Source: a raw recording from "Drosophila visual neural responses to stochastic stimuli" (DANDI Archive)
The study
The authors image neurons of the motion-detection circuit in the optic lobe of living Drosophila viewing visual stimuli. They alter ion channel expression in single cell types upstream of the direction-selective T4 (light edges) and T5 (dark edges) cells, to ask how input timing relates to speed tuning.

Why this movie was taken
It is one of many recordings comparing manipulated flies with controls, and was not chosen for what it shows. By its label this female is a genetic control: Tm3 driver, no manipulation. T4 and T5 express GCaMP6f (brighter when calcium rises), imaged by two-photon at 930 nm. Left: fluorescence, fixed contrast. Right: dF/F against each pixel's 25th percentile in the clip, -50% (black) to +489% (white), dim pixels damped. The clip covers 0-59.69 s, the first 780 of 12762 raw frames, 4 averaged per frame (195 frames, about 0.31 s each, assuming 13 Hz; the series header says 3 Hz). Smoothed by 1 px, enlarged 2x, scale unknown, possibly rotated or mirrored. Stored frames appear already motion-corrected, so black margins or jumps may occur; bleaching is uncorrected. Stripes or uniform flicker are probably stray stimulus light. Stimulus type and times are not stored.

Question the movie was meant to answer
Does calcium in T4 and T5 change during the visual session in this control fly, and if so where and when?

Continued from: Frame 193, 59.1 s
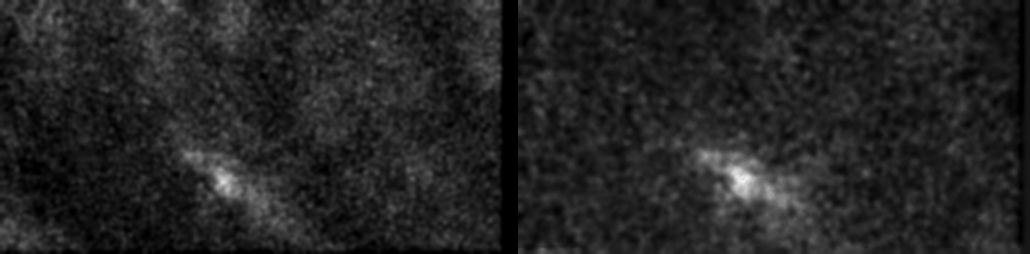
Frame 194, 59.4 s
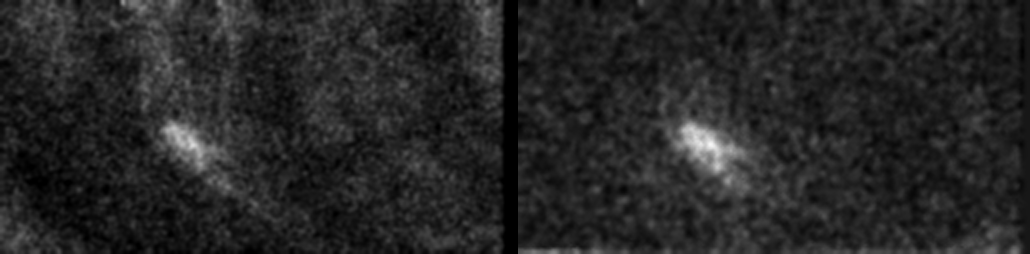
This fifth wave of T4/T5 activity has taken another step inward, and the neurites that formed a thin, weaker branch ahead of the core at 59.1 s now carry the strongest signal. In about 0.3 s that branch fills into a compact, broad patch near the top of the dF/F scale, the former core drops to a glow, and the tail toward the imaged border is almost at baseline. Probably the stimulus has reached the next retinotopic columns while calcium is cleared from those behind. The tissue seems to shift slightly again, which may exaggerate the step but would not turn a thin branch into the brightest group.

The active patch lies where the first wave was at 11.4 s, so the repeat holds for a third step in place, direction and pace. A stimulus that returns at the same speed would explain this better than spontaneous activity.

Thin strands near the group become clearer in raw fluorescence with barely any dF/F rise, so this is more likely a small focus change than calcium in their axons. The rest stays quiet.

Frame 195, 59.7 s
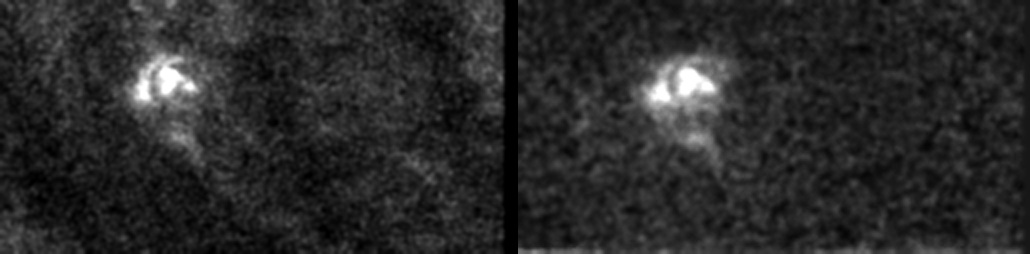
The fifth wave of T4/T5 activity has reached another group of neurites and become much stronger there. These cells were barely above baseline at 59.4 s, yet within about 0.3 s they reach the top of the dF/F scale and are the brightest structure in raw fluorescence. The patch that peaked before them drops to a weak glow with a thin tail, so drive has again been handed on while calcium is probably cleared behind it.

The active group has several lobes around a dim gap, with a fainter curved rim, as expected of branched terminals or dendrites from a few neighbouring cells. It is nearly the same pattern as at 11.7 s, 48 s earlier, so the same cells have probably met the same motion again. The jump could mean more cells recruited, better-matched motion or denser labelling. Tissue movement would not turn one patch into this lobed pattern.

The wave is unfinished as the clip ends. Three waves have now run one way along this band and two the other way along its neighbour, each leaving the other band almost silent. That is what direction-selective populations in adjoining layers should do, but without the stimulus record it is an inference.

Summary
T4 and T5 compare inputs from neighbouring visual points; in other work, motion in the preferred direction depolarises them, calcium enters, and GCaMP6f brightens. In this control fly they rested until about 10.5 s, and then five waves passed between neighbouring groups of neurites. A strong wave entered at one border, bent at 11.7 s, left the field around 12.6 s and was near baseline by 13.8 s. A weaker wave followed the same path in the same direction at 22.8-24.3 s, and a separate distant group peaked at 25.8 s. A strong wave at 32.6-34.8 s ran the opposite way along an adjoining band, and a weaker one repeated that at 45.5-46.8 s. The last, from 58.8 s, retraced the first and was unfinished at 59.7 s. Each group stayed strongly active for only a few hundred milliseconds, as expected if calcium is cleared quickly once drive ends. The orderly handover probably reflects a stimulus sweeping across retinotopic columns.

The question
Yes, and for calcium itself the answer is clear: local dF/F rises several-fold at 10.5-12.9, 32.6-34.8 and 58.8-59.7 s, and by up to about 200-300% at 22.8-24.3 and 45.5-46.8 s, with matching raw fluorescence, while most neuropil stays quiet. The frames at 11.7, 33.5 and 59.7 s show this best; those at 0.0, 28.9 and 42.5 s show rest. Movement cannot explain peaks that pass between groups while other patches hold their places; brightening along the borders is probably artefact. A field-wide glow of up to about 40% dF/F also comes and goes, but it adds the same amount to dim and bright tissue, so it is probably display light rather than calcium. Three other control flies show responses at nearly the same times, so the stimulus is probably the cause. The movie answers "where" only partly: T4, T5, named lobula plate layers and dendrites cannot be separated.

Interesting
First, the two bands seem to be opposite direction channels. Waves 1, 2 and 5 use one band and direction, waves 3 and 4 the adjoining band in reverse, and each band is almost silent during the other's waves. In other flies T4/T5 cells with opposite preferences end in neighbouring layers [PMC5582866]. Two of the three other controls pair the first four waves in the same way. I am fairly confident; stimulus directions would test it.

Second, strong waves ride on rising display light and weak waves on falling light. Light edges driving T4 and dark edges driving T5 would fit, with sweeps about 12 s apart and the set repeating after 48 s. Confidence is moderate for the edges and low for the cell types, because strength also depends on plane and labelling. Full-length traces aligned to the stimulus, with T4- or T5-specific labelling, would help.

Third, a curved strand beside the active group brightens at 11.7 s but shows no clear rise at 59.7 s, despite nearly identical lobes. It could be an axon that later lay out of focus, or belong to different cells. Confidence is low; volumetric imaging with sparse labelling would help.

